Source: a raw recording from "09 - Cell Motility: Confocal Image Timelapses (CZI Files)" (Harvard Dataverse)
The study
Cells with a constitutive red reporter were imaged hourly in hydrogels under three conditions, Control, Stiff and CondMed (inferred: untreated, gel stiffening, conditioned medium), with three gels each and three fields per gel, in four sessions. Species, cell type, gel composition, treatment timing and dose, and what hour 0 marks are not stated.

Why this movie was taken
It is one recording of a cell-motility set, not chosen for what it shows: Stiff, gel 2, field 3, last session. Ten frames 1 h apart are labelled hours 65-74 (file clocks suggest up to 1 h earlier). Both panels show one 639 µm field (10x/0.30). Left, grey: red reporter used for cell tracking, maximum projection of 27 planes (nominal step 5.67 µm), so depth is lost. Right: the same signal in red over brightfield, middle plane only, used to track gel drift. Drift in xy and focus is uncorrected: motion shared by the whole field is gel or stage drift, and brightness can change as cells enter or leave the imaged depth. Lack of red does not mean lack of reporter. The brightest parts saturate. Large round brightfield outlines are unidentified.

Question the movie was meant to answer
Do individual cells in this gel move or change shape over these hours, beyond any drift of the whole field?

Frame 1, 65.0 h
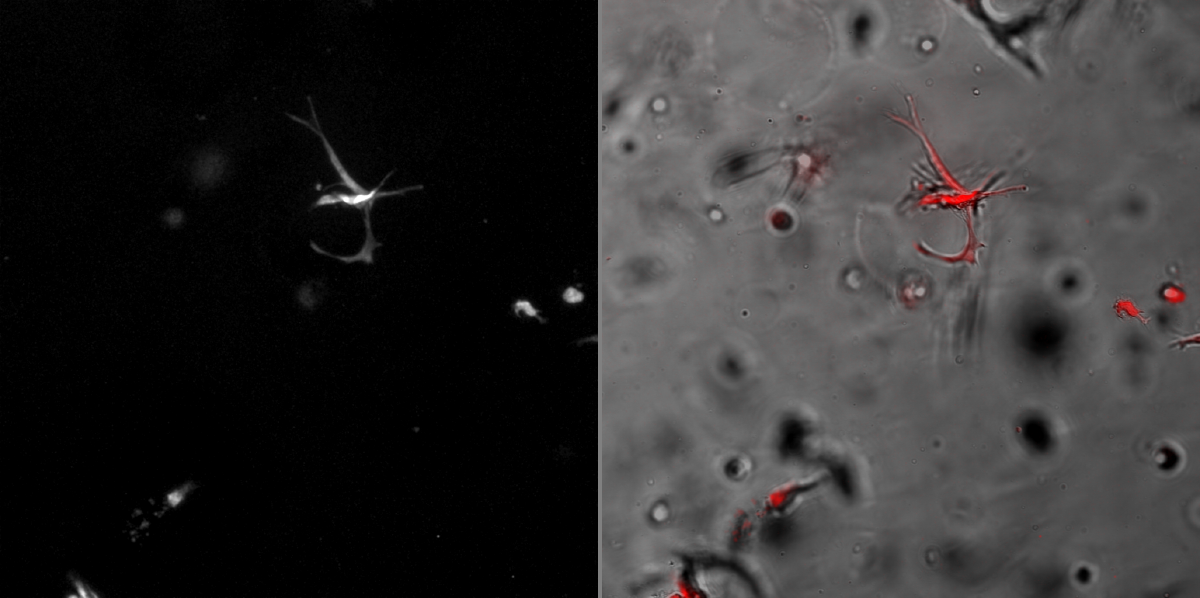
Cells carrying a constitutive red reporter are embedded in a three-dimensional hydrogel assigned to the stiffening condition. In other 3D matrices, a cell moves by extending actin-rich protrusions, anchoring them through adhesions and pulling its body forward with actomyosin. A tight mesh must also be degraded, deformed or squeezed through, so stiffening can either improve traction or confine the cell. The hourly series tests whether cells here still reshape or travel relative to their neighbours; a single frame cannot show that.

At 65 h the gel holds cells in very different states. Near the centre, a branched cell, or several touching cells, spans about 190 µm, with a forked process, a bright body and a curved arm whose angular corner bears a short pointed spur. Such spreading implies adhesion and room to extend. The arm bends along what may be the edge of a large round outline, so that boundary is possibly guiding it. Toward the right edge, two compact reporter-bright bodies lack long processes, while dim round ones may be rounded cells or their remains. At lower left, a short elongated cell lies beside a scatter of reporter-positive fragments, probably shed or left by a dying cell. An angular, spread cell at the upper right shows only weak reporter signal, where it meets the field edge, so red reveals only part of some cells.

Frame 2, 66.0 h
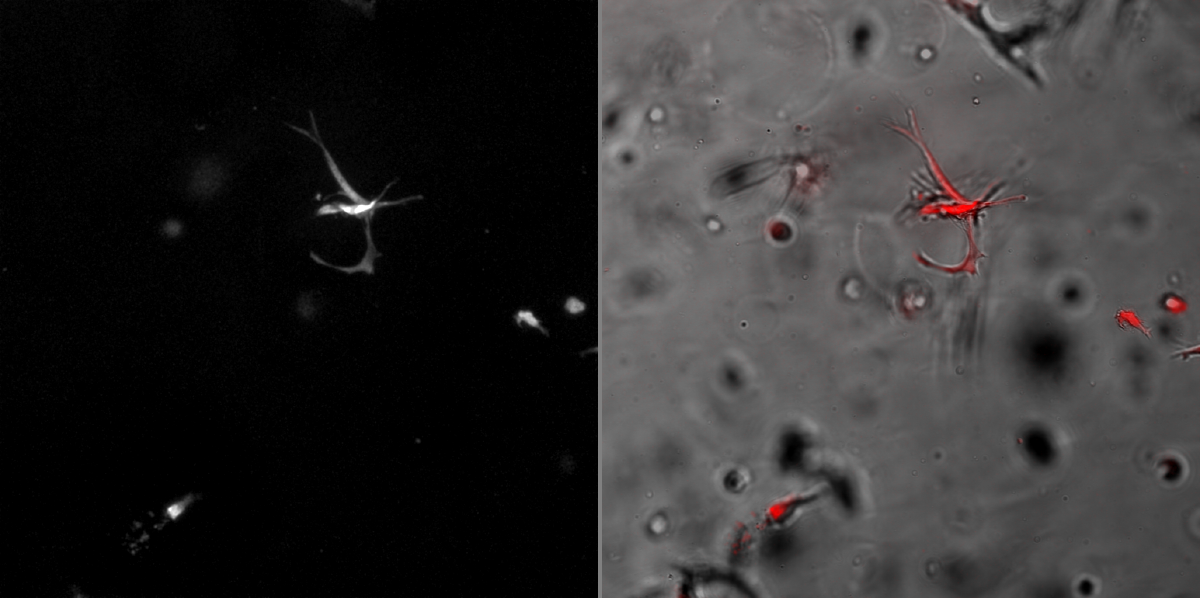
The branched cell begins to draw in one prong of its fork while the rest of it stays put. Nearly all the other displacement belongs to the gel or stage: reporter-positive cells, dim round bodies and gel specks all shift the same way by roughly 9-14 µm. Specks on opposite sides also separate by about 0.8%, which could be slight gel swelling or a focus effect.

Within that shared motion, the tip of the upper prong lies about 5 µm nearer the shaft, while the outer prong reaches as far as before. A loss at one tip with its neighbour held fits local withdrawal, probably as that tip's adhesion weakens under actomyosin tension, though one hour cannot show whether it will continue. The curved arm and its spur stay in register with the round outline and nearby gel marks, which suggests that their adhesions are holding.

The compact cells at the right and the elongated cell beside its fragments show no clear crawling. More reporter signal appears in the angular upper-right cell because drift brings more of it, or of a touching cell, into view.

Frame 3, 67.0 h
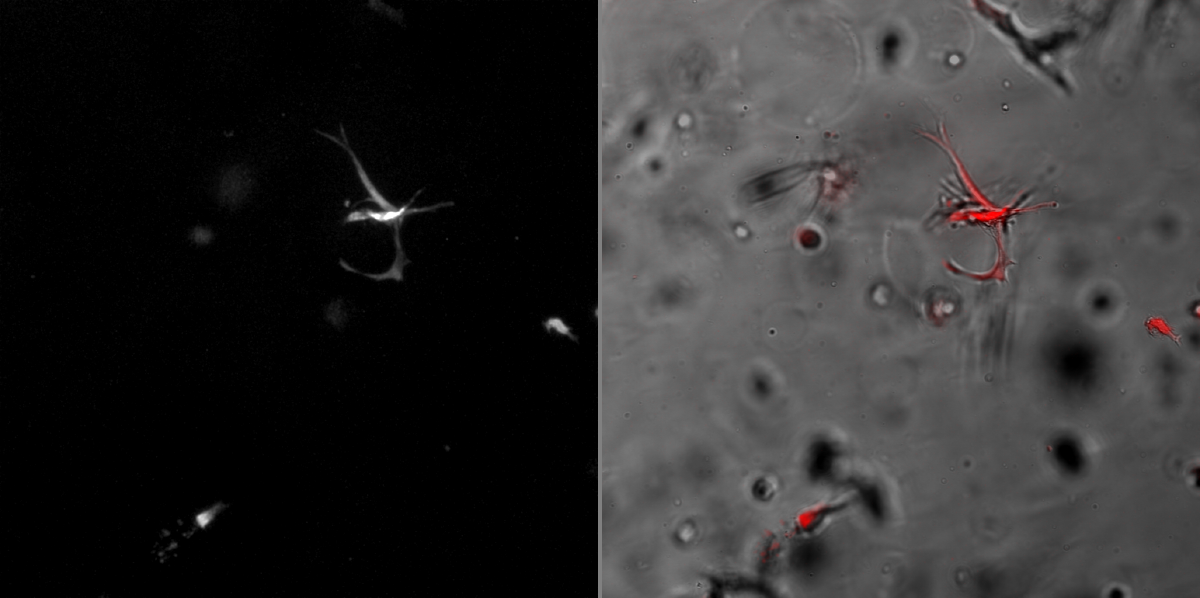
The branched cell goes on withdrawing the upper prong of its fork, and no cell body crawls. The whole field moves about 32 µm, roughly three times the previous hour's shift. Cells, dim bodies and gel specks all share this motion, so it is gel or stage drift. One compact cell is carried mostly out of view at the right edge, and that loss is not migration.

After allowing for the drift, the prong's tip lies about 6 µm closer to the shaft, making about 12 µm since 65 h, while the other prong and the curved arm keep their places. In brightfield a faint pale strip, edged like the prong itself, now lies in the gel where the tip was. An emptied space is what withdrawal would leave; tilting of the prong in depth would not obviously do so. Weakened tip adhesion under actomyosin tension could let one prong shorten while the others hold; adhesion and force are not measured here. The bright body does not follow, so the cell is adjusting a process rather than crawling. The elongated cell and its fragments show no clear independent movement.

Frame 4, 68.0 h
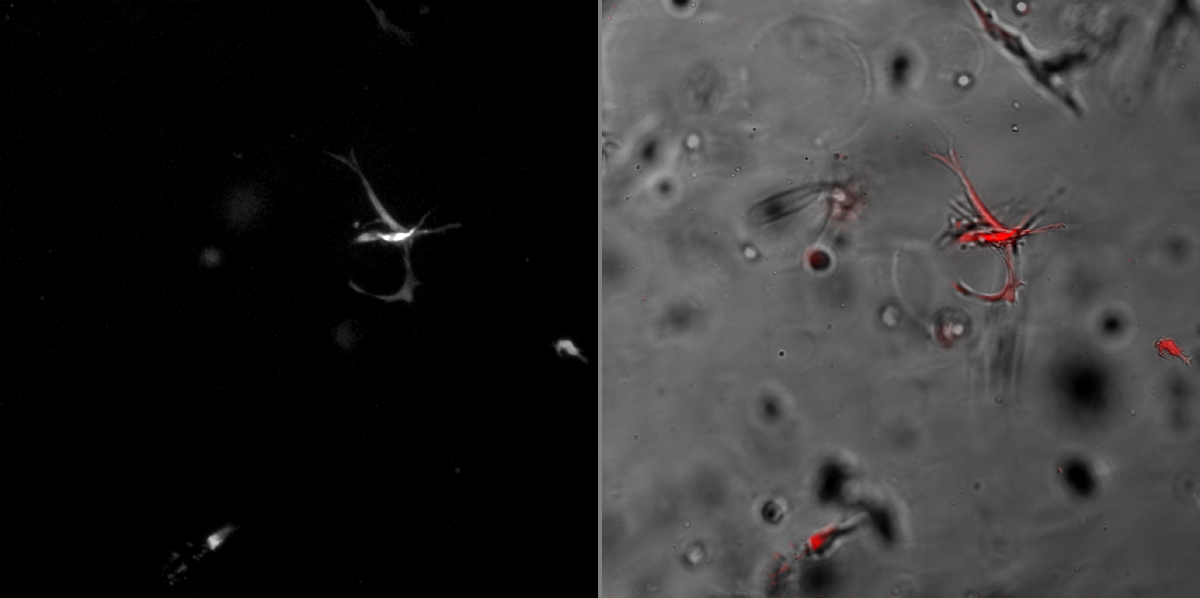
The branched cell keeps retracting its upper prong at a steady pace, while all the followed cell bodies stay with the gel. A shared shift of about 25 µm carries the branched cell, compact right-hand cell, elongated cell with its fragments, dim round bodies and gel specks together.

With that drift removed, the prong's tip has moved about another 5 µm toward the shaft and only a short stub remains, while the outer prong still reaches its old place. Three successive hours of similar shortening make this progressive retraction, at about 5-6 µm per hour. The pale strip left behind it in brightfield has lengthened to match, as if the prong had occupied a channel that stays open in the gel. That would suggest a matrix too slow or too elastic in its new shape to close at once, whether the cell cut the channel or pushed it open.

The curved arm and its spur keep their shape, consistent with stable adhesions and a sustained force balance. Streaks beside the arm's angular corner stay aligned with it. They might be gel strained by the cell or out-of-focus processes, but nothing here measures traction.

More reporter-positive length is visible in the upper-right cell because drift carries it farther into the field, so this is neither growth nor new expression.

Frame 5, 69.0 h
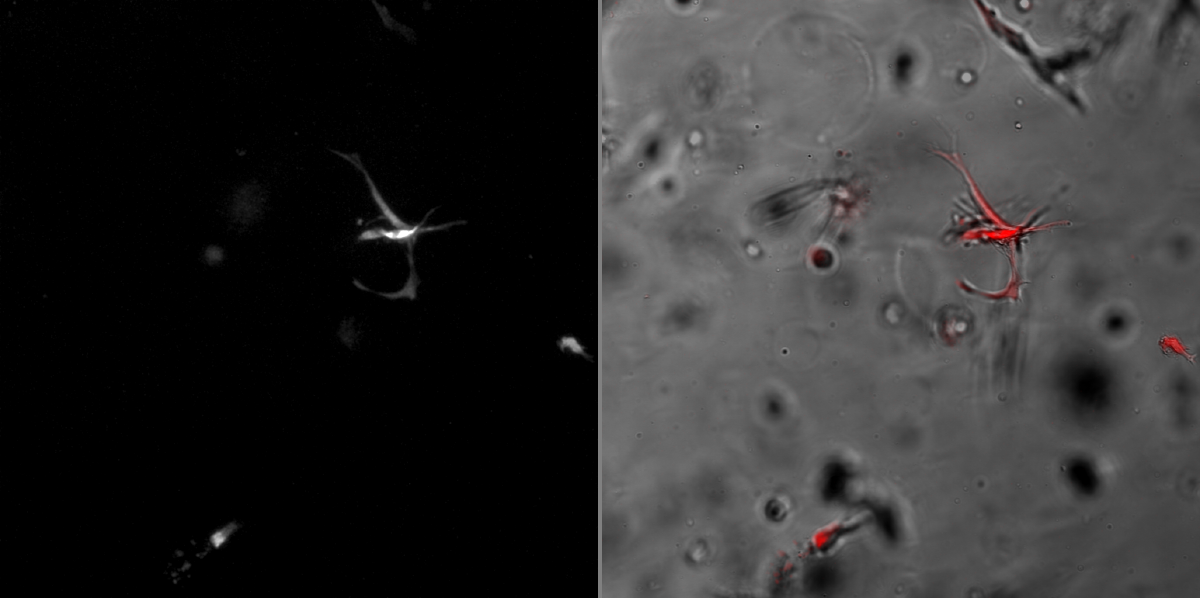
The branched cell has now drawn its upper prong almost completely into the shaft. The shared drift falls to about 4-5 µm, so this hour is a clean test of independent change: the prong's tip has moved a further 6-7 µm and leaves only a blunt, web-like shoulder beside the outer prong. Since 65 h it has shortened by about 24 µm at roughly 6 µm per hour. The pale empty strip in brightfield runs on from this shoulder along the prong's former path.

The outer prong, straight process and curved arm keep their positions relative to the body and nearby gel, so the withdrawal is local. Probably the prong lost its tip adhesion and cortical tension hauled it in while other attachments held, although neither is measured. The spur on the arm's corner is also shorter in the reporter signal, but a thin line still marks its full reach in brightfield.

The branched cell, elongated cell with its fragments and dim round bodies shift with the gel, leaving no crawling above a few micrometres. Stable adhesion or confinement by a tight mesh could each hold the bodies like this. The compact right-hand cell's broader end looks slightly rounder and its lobes less distinct, perhaps minor surface reshaping or a small focus change, and its body does not advance.

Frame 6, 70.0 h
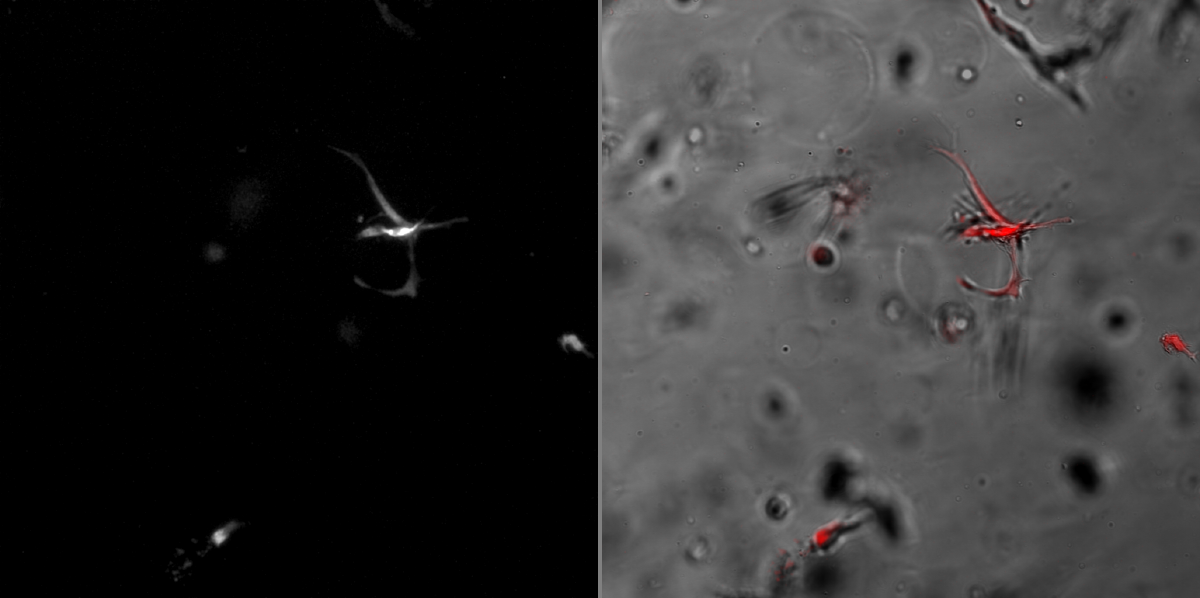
The branched cell has finished absorbing its upper prong and is now thinning a second process while its body stays put. Gel specks and neighbouring cells shift together by only about 1-3 µm, so neither change can be blamed on lateral drift. The upper process runs into a single curved tip: the outer prong still reaches its place, and the withdrawn prong leaves only a low shoulder that moves no farther. The retraction therefore stops at the branch point, where the remaining prong probably still holds the shaft. The channel the prong vacated stays visible in brightfield, so the gel has not closed over it.

A fine side process near the bright body has lost most of its reporter signal and its visible end lies about 6-7 µm nearer the body. A small bright bead beside the body dims only slightly, and in brightfield the process itself is now broken into beads, so focus alone is a poor explanation. Probably its cytoplasm has drained back, leaving a thin tether, or its tip has partly retracted. The neighbouring straight process and curved arm hold.

The compact cell's notch is distinct again, so its earlier rounding was no lasting change. No cell visibly crawls.

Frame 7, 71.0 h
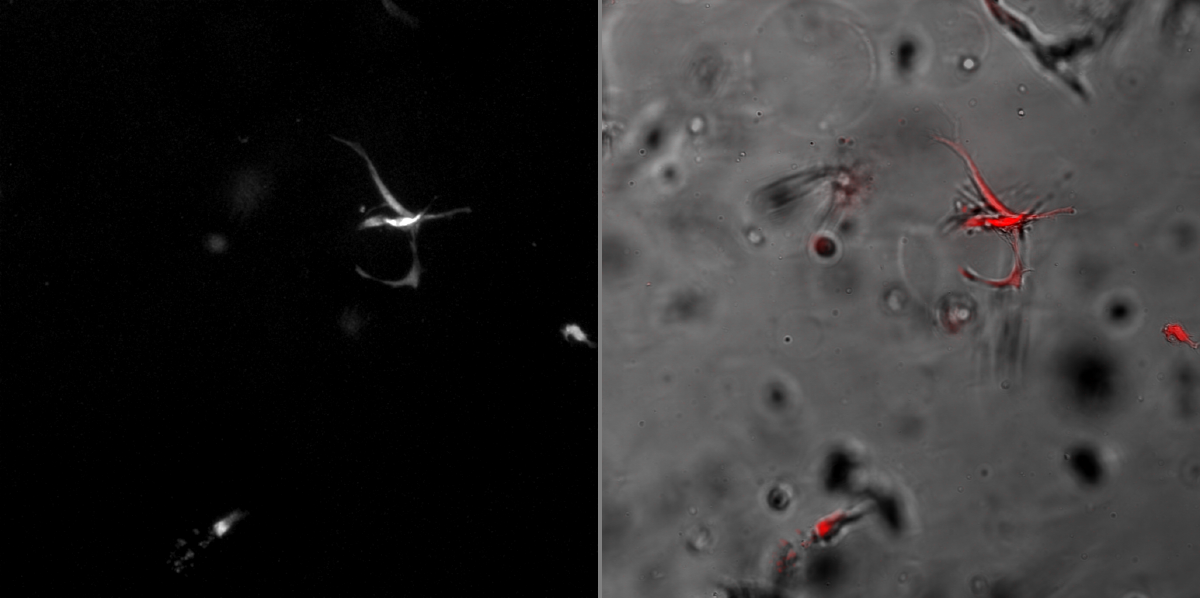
The cells stay anchored, and the branched cell keeps the simplified shape it reached an hour ago. The whole field shifts about 10 µm, with gel specks, dim round bodies and all the reporter-positive cells moving together, so this is gel or stage drift. The upper process keeps its single curved tip, with no fork regrown; a low, broad shoulder still marks where the prong joined. The vacated channel beyond it remains visible in brightfield. Local loss of one prong has left the remaining attachments able to hold the shaft.

The fine side process beside the bright body is a little clearer but reaches no farther than at 70 h, still about 5-6 µm short of its earlier end. Several cells are brighter together, so signal level or focus probably explains its better visibility. Its shortening has therefore lasted two frames, which favours a real change in the process. The straight process and curved arm match the drift to within about 2-3 µm, as expected if adhesion or confinement holds them. The compact and elongated cells do not crawl, and the upper-right cell loses reporter-positive length only as drift carries it out of the field.

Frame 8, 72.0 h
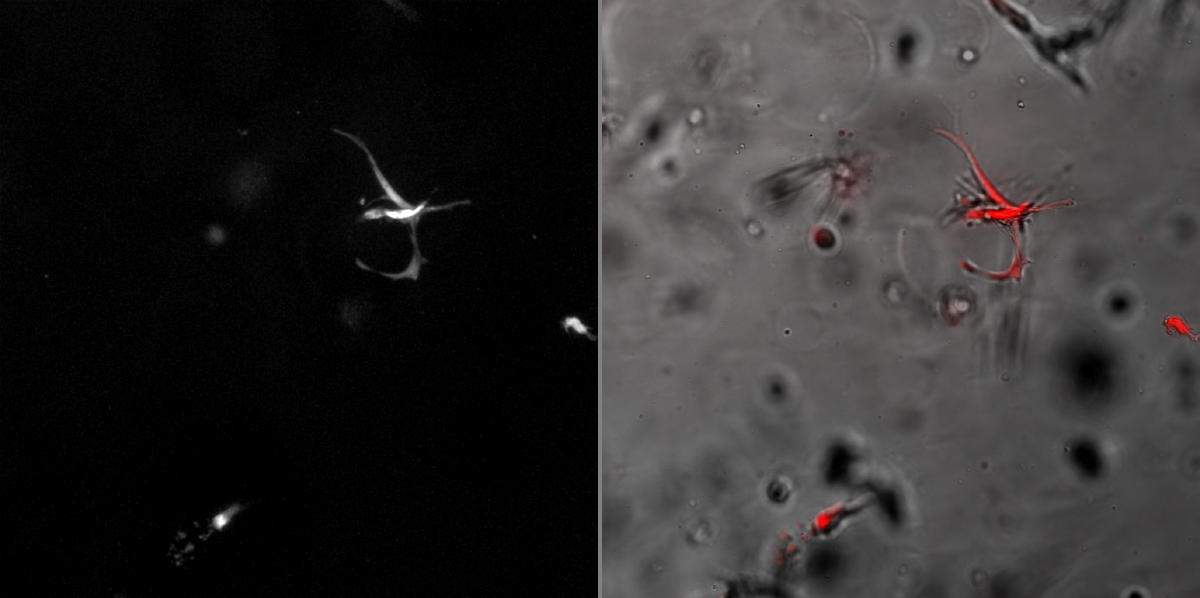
The cells stay anchored, and the branched cell refills one small extension while smoothing over another. Gel specks, dim bodies and all the reporter-positive cells shift together by about 8 µm, so this is again gel or stage drift.

With that removed, the spur on the outer side of the curved arm's angular corner, a faint thread at 70 and 71 h, is again a broad point. It occupies the same site and reaches about as far as the spur seen from 65 to 68 h, and a thin line marked that path in brightfield in between. It is therefore an old extension filling again rather than a new protrusion, probably by cytoplasm or actin re-entering a tether that had stayed attached. Its signal roughly doubles relative to a bright bead beside the cell body, more than general brightening would give.

The shoulder left by the lost prong is flatter, as if the cortex there is being taken into the shaft. The fine side process keeps its reach but looks beaded and interrupted near its end, so it is probably still thin. The straight process holds, and the compact and elongated cells do not crawl.

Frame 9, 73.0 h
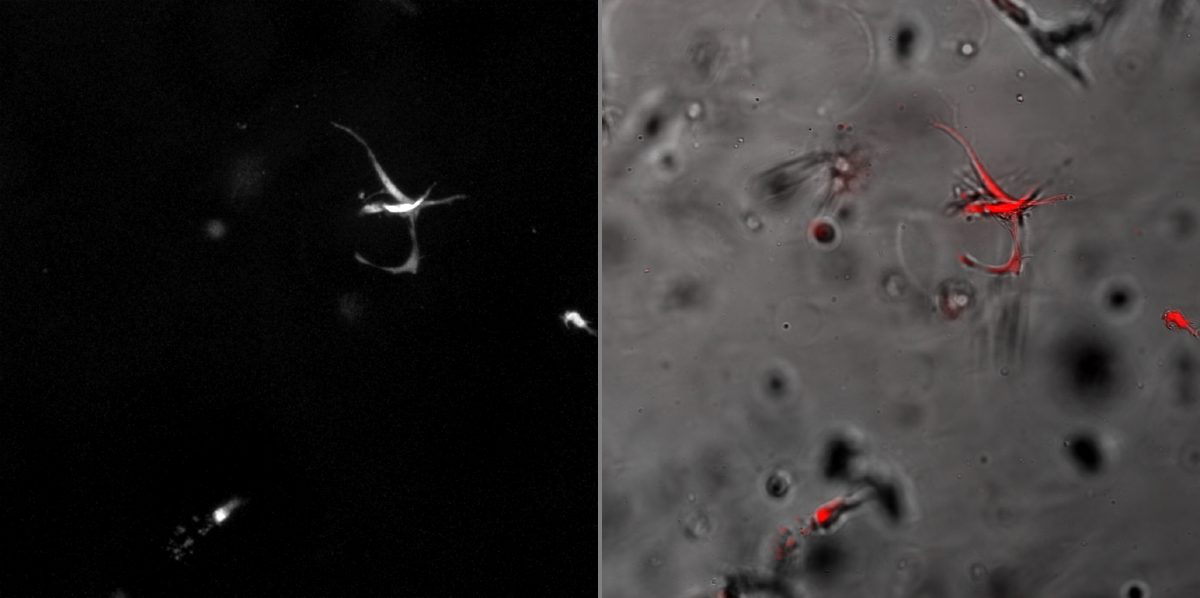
The branched cell keeps its anchorage while redistributing material among its finest extensions. Gel specks, dim bodies and the other cells share a drift of about 6-7 µm, and the branched cell's body, upper process and curved arm follow it closely. The upper process is now evenly slender where its second prong once joined, so the last of the shoulder has gone.

The spur seen an hour ago on the arm's angular corner thins again to a faint thread. Detail elsewhere is as sharp or sharper, so overall blur is a poor explanation, and in brightfield a thin line still reaches the spur's old end. The cell has probably withdrawn cytoplasm from an attached tether rather than losing the extension.

The fine side process, beaded and interrupted at 72 h, is now continuous but reaches no farther. Its base brightens about threefold relative to a nearby bright bead and it is darker in brightfield too, so refilling with cytoplasm is likelier than a change of focus. The straight process dims at its last few micrometres, but its end knob stays in place in brightfield, so this is not retraction of the tip.

The compact and elongated cells do not crawl, so any activity here remains local reshaping.

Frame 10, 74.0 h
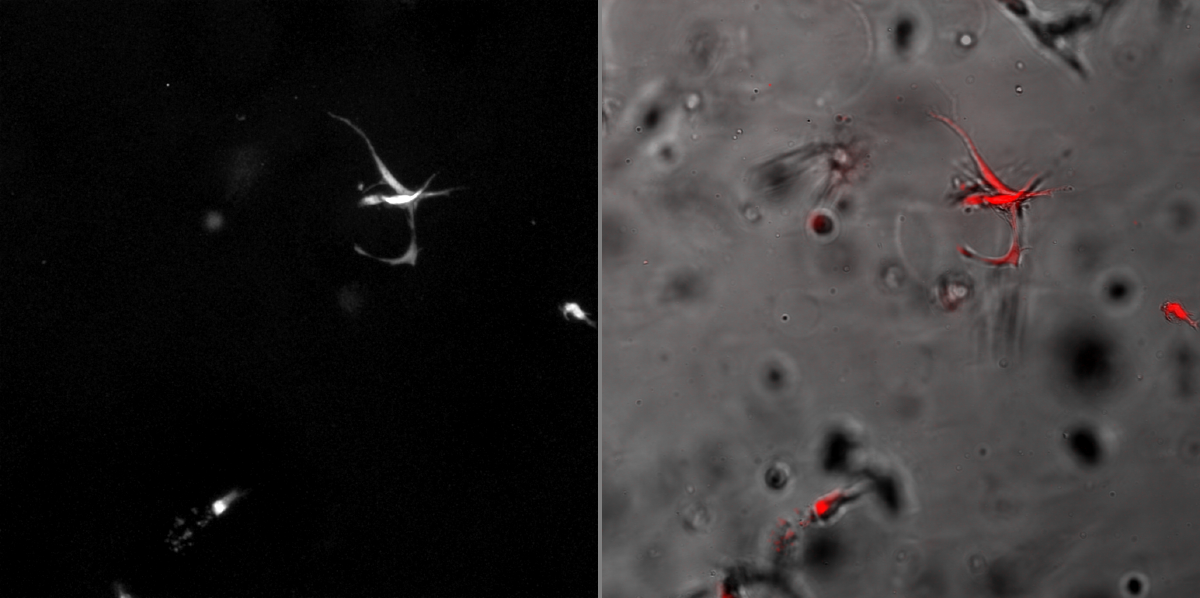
The cells end the series still anchored, with the branched cell thinning one process while its attachments hold. Gel specks, dim bodies, fragments and all the reporter-positive cells share a drift of about 8-10 µm. Once that is removed, the branched cell's body and curved arm stay in register with the gel.

The outer 20 µm or so of the straight process loses most of its reporter signal, yet a faint thread and its end knob in brightfield still reach as far as before. Probably cytoplasm is draining toward the body and leaving a thin attached tether; whether the tip will follow is not shown. The fine process beside it reaches about 5 µm farther, regaining much of the length lost at 70 h. The arm's corner still carries a thin thread.

The compact and elongated cells do not crawl, and drift brings more of a cell into view at the lower edge. Across these hours the clearest cell-driven change is the withdrawal of the fork's upper prong, about 24 µm between 65 and 69 h, and the channel it left is still open five hours later. Stable adhesion or confinement could each explain why the bodies stay, but this field alone ties neither to stiffening.

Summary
Reporter-labelled cells in this 3D gel hold position while one of them withdraws and refills its processes. In other matrices, protrusions adhere and actomyosin pulls the body forward, but tight pores can block passage. Here, a branched cell, possibly several touching cells, kept its bright body and curved arm in register with the gel from 65 to 74 h. Its upper process ended in a fork at 65 h. The upper prong then retracted steadily, about 24 µm by 69 h at roughly 6 µm per hour, while the outer prong held. Its stub smoothed into the shaft by 73 h, leaving a single tip. In brightfield an empty channel marks the prong's former path from 67 to 74 h. Local adhesion loss and withdrawal under tension is the likeliest mechanism, though neither was measured. A fine side process thinned and shortened at 70 h and refilled by 73 h. A spur at the arm's corner, present from the start, thinned and refilled without losing its path, and the outer 20 µm of the straight process had mostly dimmed by 74 h with its end still in place. The compact and elongated cells did not crawl. Balanced adhesion and confinement both remain possible explanations.

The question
The movie answers most of it for this field. No followed cell body clearly travels: relative to nearby gel marks the branched cell's body shifts about 2 µm in 9 h, and the compact and elongated cells about 4-6 µm, slow and smooth enough to be uneven gel distortion with depth. The branched cell does change shape: its prong retracts in four successive hours, far beyond the 2 µm shift of its body, and the vacated channel argues against tilt. Projection still hides movement in depth, so slow crawling of a few micrometres is not excluded. Few cells were followable, and some crossed the field edge. In one control field viewed alongside, cells also stayed largely in place while one process end became forked, so holding position with local reshaping is not peculiar to stiffening; these few fields cannot compare rates.

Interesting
1. The gel itself may be swelling. Widely spaced brightfield marks separate by about 1% by 67 h, 2% by 70 h and 3% by 74 h, unevenly and still rising, though more slowly. Fields from the other two Stiff gels also expand, by about 2-4%, while two Control fields and one CondMed field contract by about 0.5%. Confidence is high for the separation, moderate for a link to the Stiff condition and low for swelling as its cause, since motion with depth could contribute. In another hydrogel, swelling was a mechanical stimulus distinct from stiffness, and cells elongated along its axis (PMC9036035). Tracking embedded beads in 3D, with and without cells, would test this.

2. The retracted prong leaves a channel that stays open for at least five hours. The cell may have cut it with proteases or pushed the gel aside irreversibly; an elastic mesh that was only stretched would be expected to close. Confidence is high for the strip and moderate that it is empty gel. A dye that fills fluid spaces, with and without protease inhibitors, would test this, and longer imaging would show whether cells reuse such paths.

3. Reporter-positive fragments stay beside the elongated cell, in a similar scatter, from 65 to 74 h. They may be remains of a dying neighbour or material shed by that cell, trapped by the mesh. Persistence is fairly certain; origin is not. Membrane and death markers, imaged from before the fragments appear, would distinguish these.

